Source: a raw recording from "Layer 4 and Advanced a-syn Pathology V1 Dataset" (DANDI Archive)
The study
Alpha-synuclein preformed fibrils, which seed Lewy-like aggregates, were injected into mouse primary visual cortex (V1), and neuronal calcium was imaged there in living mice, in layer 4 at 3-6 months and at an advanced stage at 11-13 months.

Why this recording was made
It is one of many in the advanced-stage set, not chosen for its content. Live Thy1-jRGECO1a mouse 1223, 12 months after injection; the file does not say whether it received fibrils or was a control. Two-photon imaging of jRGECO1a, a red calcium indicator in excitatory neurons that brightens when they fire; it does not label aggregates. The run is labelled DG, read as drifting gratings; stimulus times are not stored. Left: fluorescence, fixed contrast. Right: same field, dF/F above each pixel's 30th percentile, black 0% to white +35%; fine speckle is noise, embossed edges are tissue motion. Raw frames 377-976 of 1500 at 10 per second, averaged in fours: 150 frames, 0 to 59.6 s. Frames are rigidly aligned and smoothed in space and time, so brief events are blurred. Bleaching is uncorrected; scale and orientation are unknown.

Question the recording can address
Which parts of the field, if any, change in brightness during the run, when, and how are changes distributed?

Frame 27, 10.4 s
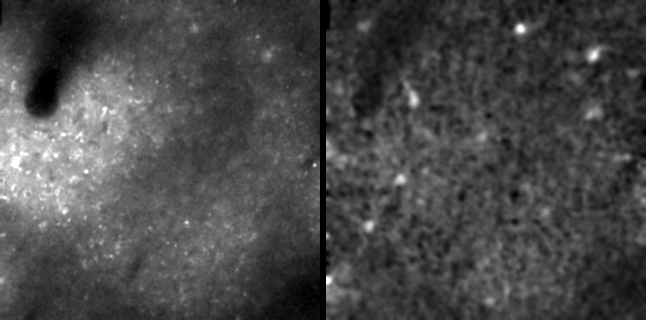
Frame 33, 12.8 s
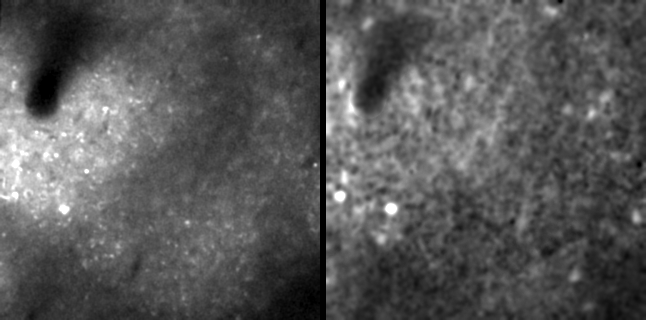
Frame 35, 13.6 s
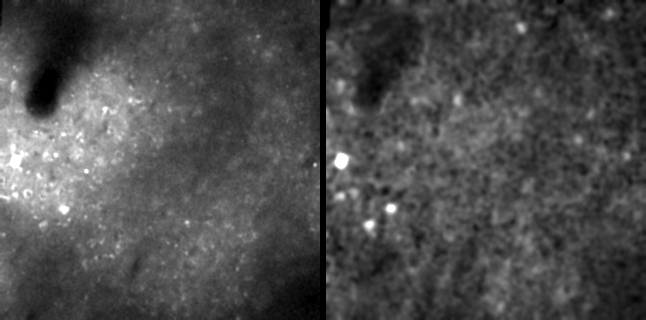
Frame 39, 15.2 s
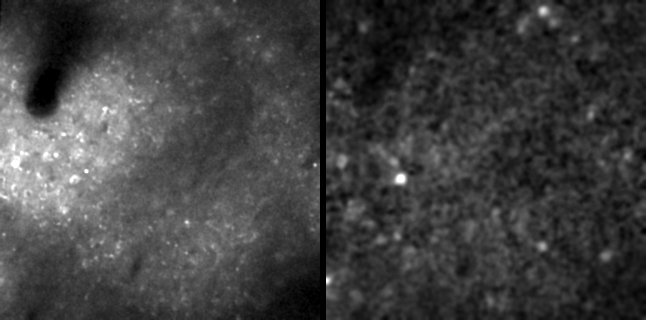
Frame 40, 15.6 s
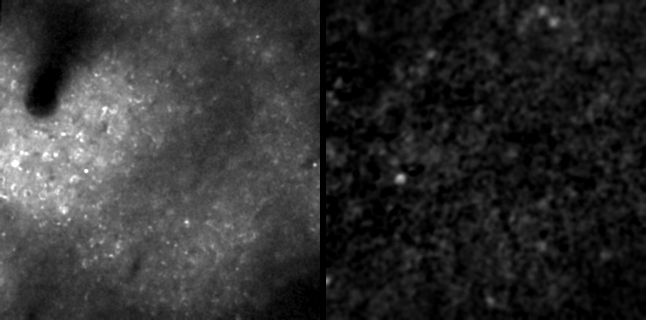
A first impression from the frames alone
A whole scattered ensemble from about 10.0-10.4 s appears to return at about 42.8-44.0 s, roughly 32 s later. In the frames, by-eye position matching finds the same set at both times, including the vessel-side cell with the same tapered shape and the spot flanking the vessel that the notes could not classify at 43.6 s. Two other sets show a similar lag. The lower-edge pair plus a source near the bottom margin at 3.2-3.6 s are lit again at 35.6 s, and one mid-field cell is lit at 22.0 and 54.4 s. The notes stress a 12 s recurrence of single cells, and 32 s is a multiple of 4 s but not of 12 s. Inference: a stimulus sequence with a longer super-cycle, or reuse of a stored cortical ensemble. The repeat also makes motion a less likely origin for the vessel-flanking spot, unless the motion itself repeats.

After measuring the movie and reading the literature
Some visual cortex cells relight after 32 seconds
Six hand-picked spots in mouse visual cortex that lit up at about 10 s lit up again about 32 s later (two only weakly), but this was not a whole group or unique to 32 s in this clip; a stronger 32 s repeat in two other runs suggests, without proving it, a repeating sequence of visual stimuli.

The tests that would settle the cause cannot be run: grating times and order are not stored, and only 60 s of each run is available. What follows separates what was seen from what is guessed.

Seen: single cells return. All six named sources have matching footprints at 10-11 s and 43-44 s (r 0.88-0.98), so the vessel-flanking spot is the same object both times. Three of six exceed z 4 in both episodes, and two return weakly. In-plane motion is too small to explain them; focus motion was not tested.

Seen: it is not a whole ensemble. Six of 14 detected sources active near 10.4 s are active near 42.4 s, against 2.5 expected (p 0.018, uncorrected). One of the brightest does not return, and three of the six named cells fire again at 55-57 s. The two supporting pairs rest on three sources and one source, neither significant.

In this clip the claim of a special 32 s lag fails its own test. The 12 and 44 s lags are stronger; 32 s has p 0.17, or 0.65 when the 10-14 s episode is removed. Only four of seven eight-step trial pairs exceed the mean.

Other movies revive it in part. In two of five, 32 s is the strongest lag (p 0.002), with 7 of 7 pairs in mouse 1229 and 5 of 7 in another run of this mouse. One movie is equivocal, one negative (1 of 7), one uninformative. Similarity follows a roughly 4 s comb in five of six movies, and is best about 1 s after multiples of 4 s on the run clock in those five, which favours a stimulus clock. Against this, event onsets are not clustered at one 4 s phase in five of six movies, this one included, and the one movie with clear locking has no 32 s repeat. Temporal averaging and smoothing of about 1 s may dull onset timing but would not create a 32 s lag.

My reading, at about 70%, is a stimulus order that tends to repeat after eight 4 s steps, with tuned cells firing again. Eight conditions, fixed order and the stimulus as cause are all inferred; the order could not be aligned across movies. A whole-field rise near 12.8 s contributes. A stored ensemble is not needed, but not excluded here.

Tuned V1 cells recurring with each pass of ordered gratings are in print (PMC8397766), as are tuned cells in this mouse line with eight directions (PMC6181368). No source paper was found. Nothing here bears on synuclein, since treatment is unknown. What remains is a lead for recovering missing stimulus timing.

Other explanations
1. Gratings in random or block-random order, with 32 s one of several repeats: about 15%. For: this clip's own lag test, and rec_16238707. Against: 7 of 7 and 5 of 7 eight-step pairs in two movies.
2. Whole-field state or arousal joining unrelated cells: about 10% as main cause, likely a contributor. For: global brightening at 12.8 s; removing 10-14.4 s weakens the 32 s lag; named cells active again at 55-57 s. Against: subtracting the common source mean left the pair counts unchanged in all six movies, and the 43 s episode is not a global rise.
3. Spontaneous reuse of a stored ensemble: about 5%. For: onsets in this clip are not locked to the 4 s clock. Against: the same 32 s lag appears in another mouse. The clip cannot exclude it.
4. Motion: under 3%. In-plane residual SD 0.14 and 0.08 px, at most 0.3 px at either episode, and shift distance at 32 s is ordinary. Focus motion is untested.
5. By-eye selection giving a chance pair of episodes: footprints make the single cells real, but 6 of 14 overlap at p = 0.018 would not survive correction for 14 windows. This affects the "ensemble" claim, not the single cells.
6. Processing: fourfold averaging and smoothing (about 1 s) blur timing and could merge successive events and dull onset locking, but impose no 32 s lag. The per-pixel 30th percentile baseline is constant in time. My 20 s detrend lowers short lags and could favour 12 s over 4 and 8 s; it does not single out 32 s. Clip length makes 44 s and longer lags rest on few pairs. Repeated frames are excluded by different amplitudes and members.

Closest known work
Nearest: PMC8397766 (passages opened): V1 two-photon imaging with 12 gratings presented in order, 2 s each with 4 s gray, 8 repeats; grating responses stable. Same: tuned cells recur with each pass of an ordered sequence. Differs: GCaMP6s, known stimulus times, 72 s cycle, no synuclein.
PMC6181368 (passages opened): Thy1-jRGECO1a mice, gratings in 8 directions, subsets of V1 cells tuned. Differs: anesthetized, no recurrence analysis.
PMC8376248 (passages opened): V1 ensembles lasting weeks; one orientation at random intervals, so no sequence cycle.
PMC8643497 (passages opened): cortical calcium imaging after striatal synuclein seeding; passages returned were references only.
Left as new: only an inferred stimulus period for an unlabelled dataset, not a biological finding.

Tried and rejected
Named-source positions in a check were wrong and are discarded for a check. Baseline-subtracted trial vectors gave no special 32 s lag here (p = 0.18) but did in the two strong movies (p = 0.0055, 0.003). With a looser trial window the eight-step test gave p = 0.12 here, 0.005 and 0.018 in the two strong movies, 0.90 in rec_16238707. Aligning trial matrices across movies by absolute trial number failed once lag trend was removed. Spectra of mean activity did not isolate 4 s, except partly in rec_16238707. Onset-phase clustering at 4 s failed in 5 of 6 movies. Shared-phase comb test failed in 5 of 6. Split-half reliability of this clip's lag profile is only 0.45, against 0.82-0.84 in the strong movies.

